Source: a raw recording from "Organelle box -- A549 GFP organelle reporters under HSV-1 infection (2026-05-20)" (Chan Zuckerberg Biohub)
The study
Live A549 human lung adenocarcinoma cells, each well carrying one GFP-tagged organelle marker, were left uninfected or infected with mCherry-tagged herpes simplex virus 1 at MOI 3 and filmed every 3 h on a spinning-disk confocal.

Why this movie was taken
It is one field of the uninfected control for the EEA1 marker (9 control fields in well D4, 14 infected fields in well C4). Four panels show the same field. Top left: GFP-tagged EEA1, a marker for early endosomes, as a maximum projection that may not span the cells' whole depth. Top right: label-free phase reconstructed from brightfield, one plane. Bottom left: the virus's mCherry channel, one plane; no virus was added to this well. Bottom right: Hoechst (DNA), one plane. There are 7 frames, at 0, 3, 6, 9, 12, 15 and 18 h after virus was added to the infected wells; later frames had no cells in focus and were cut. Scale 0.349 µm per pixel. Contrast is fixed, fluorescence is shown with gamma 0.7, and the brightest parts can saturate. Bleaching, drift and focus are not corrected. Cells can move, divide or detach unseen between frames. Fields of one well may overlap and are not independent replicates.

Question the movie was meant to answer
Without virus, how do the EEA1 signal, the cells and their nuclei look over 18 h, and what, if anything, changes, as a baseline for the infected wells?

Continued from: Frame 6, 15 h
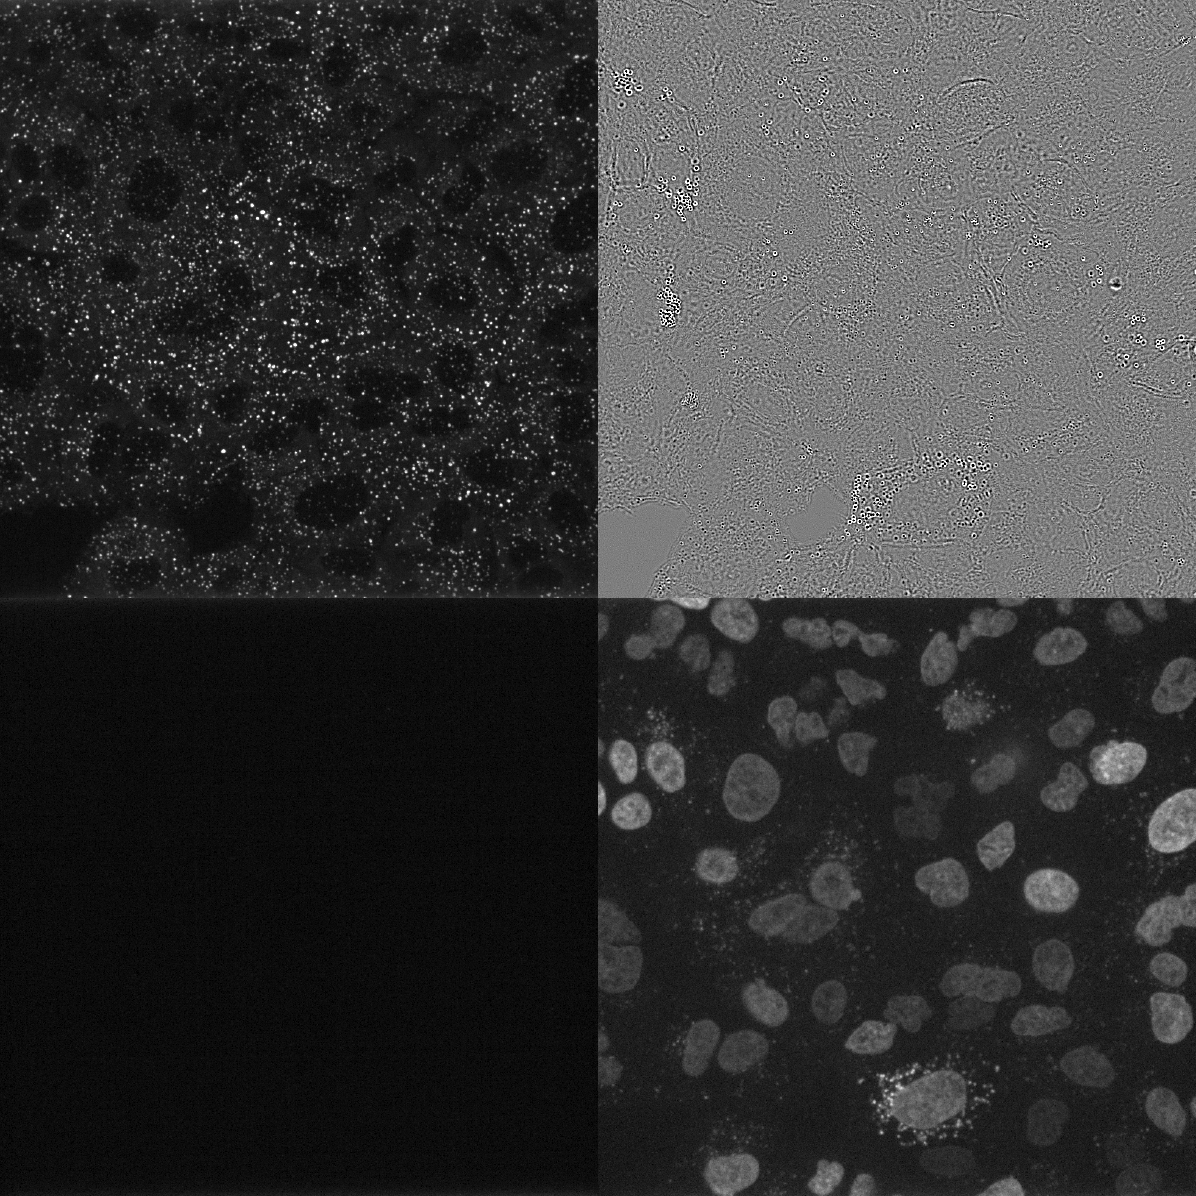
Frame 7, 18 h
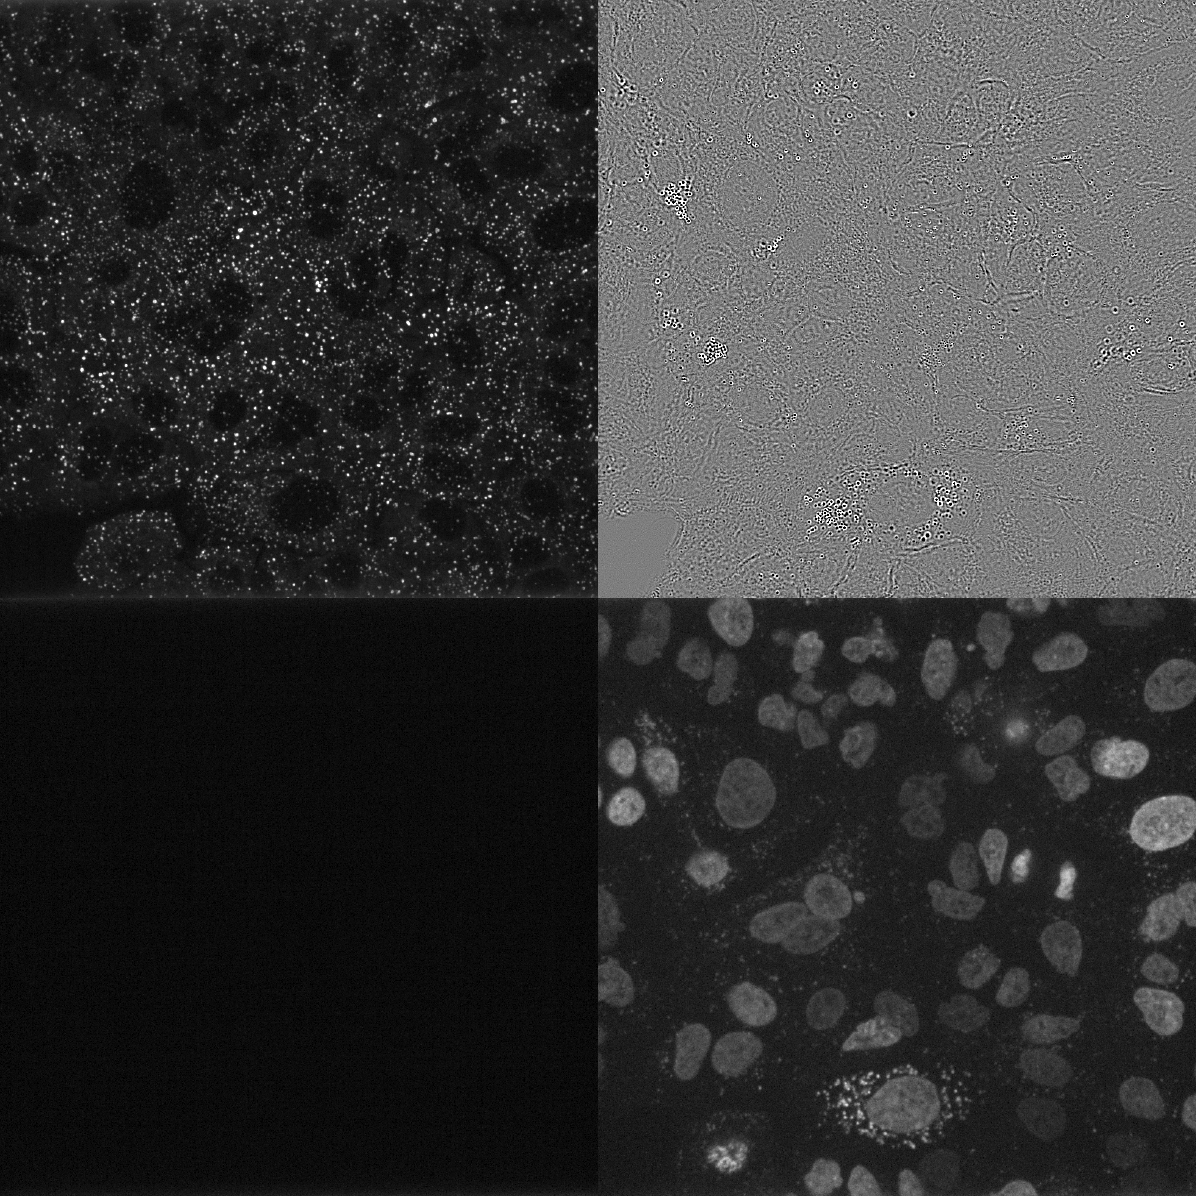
The uninfected sheet is still dividing at 18 h, and this frame catches segregation itself. Right of centre, the bright interphase nucleus of the cell that briefly retracted at 3 h has become two compact, roughly parallel DNA bars about 17 µm apart, as in late anaphase or telophase, when the spindle has pulled sister chromatids apart. Beside the large gap, another nucleus has become irregular condensed clumps and its cell has rounded behind a dark EEA1 rim, probably in prometaphase. Near the top, the nucleus ringed by Hoechst specks has been replaced by two small, dim nuclei under two curved cell outlines, with specks beside both, so that cell probably divided too. The daughters above the droplet-rich cell remain together and partly overlap. Farther up, a notched nucleus has given way to two, by division or by separation of overlapping nuclei.

The droplet-rich cell has shifted and spread across the smaller gap, closing it. A blurred bright DNA spot now lies close to the faint glow of 15 h, among refractile droplets. It may be the extruded dead cell, or another dead or rounded cell above the plane.

EEA1 remains in scattered puncta, including in the rounded cell, and mCherry stays empty. The baseline is therefore ongoing division, gap closure and occasional probable death without sheet-wide early-endosome reorganisation.

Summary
These A549 cells form an epithelial-like sheet that grows by division and closes free space by spreading, while a scattered EEA1-positive early endosome pool persists. Cell-free area fell from about 5,000 to 900 µm². Cells closed the upper gaps by about 9 h, divided the lower one by 6 h and left a single corner gap at 18 h.

Division continued throughout: condensed masses at 0 h became interphase daughters by 3 h, probable mitotic chromatin appeared at 6 and 12 h, new nuclear pairs appeared at 9, 12 and 15 h, and sister DNA masses were separating at 18 h. Nuclei rose from about 50 to over 70 and were often smaller. Their Hoechst signal fell by about 40%, also in a nucleus that had not yet divided, so bleaching or dye loss contributes.

One rounded cell kept condensed chromatin from 0 h. It shrank to a pyknotic body and disappeared between 12 and 15 h, and neighbours covered its place, probably after extrusion. EEA1 stayed at roughly 2,300 to 2,500 detected puncta per field, spaced slightly more evenly, though the initially brightest central cells stood out less later. Spreading, redistribution or bleaching could explain that. mCherry stayed empty.

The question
Without virus, early endosomes remain dispersed puncta from 0 to 18 h, with no sheet-wide clustering, collapse or loss. The cells become more crowded, keep dividing and close gaps, with one probable death. Nuclei are mostly interphase but include lobed forms and small DNA bodies from the start, so these alone cannot indicate infection.

The movie answers the question clearly for overall organisation: compare 0, 9 and 18 h for EEA1 and gaps, and 12 to 18 h for division. Two other control fields of this well also kept or gained puncta. In one infected field, puncta fell by about half by 6 h as cells retracted and mCherry appeared, and many nuclei showed DNA pushed to the rim at 12 h; neither change occurred sheet-wide here. Amounts per cell remain uncertain, because bleaching, focus and cell thickness affect brightness, and fields of one well are not independent.

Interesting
1. Hoechst-positive specks accumulate around some nuclei, most strongly in the droplet-rich cell, and increase in the other control fields too. They do not coincide with EEA1 puncta. They could be dye trapped in lysosomes, mitochondrial DNA or mycoplasma. LAMP1 and mitochondrial markers, a mycoplasma PCR and an undyed control would separate these.

2. Some cells may have left the cycle. The droplet-rich cell keeps a large nucleus, and another at upper left enlarges from about 250 to 390 µm² without an observed division. That nucleus shows no gain in Hoechst signal, so flattening is at least as likely as polyploidy; senescence and slow cycling remain possible. Confidence is low to moderate. DNA-content measurement, EdU and a FUCCI cell-cycle reporter would test it.

3. The dying cell kept compact chromatin for at least 12 h before its site was sealed. A faint DNA glow at 15 h and a blurred spot among droplets at 18 h, about 30 µm away, may be its body above the sheet. It may have died after failed mitosis; I am fairly confident of death but not of its route. Filming every 5 to 10 min in z-stacks, with phospho-histone H3 and caspase-3 markers, would show the order and whether neighbours expel or engulf it.

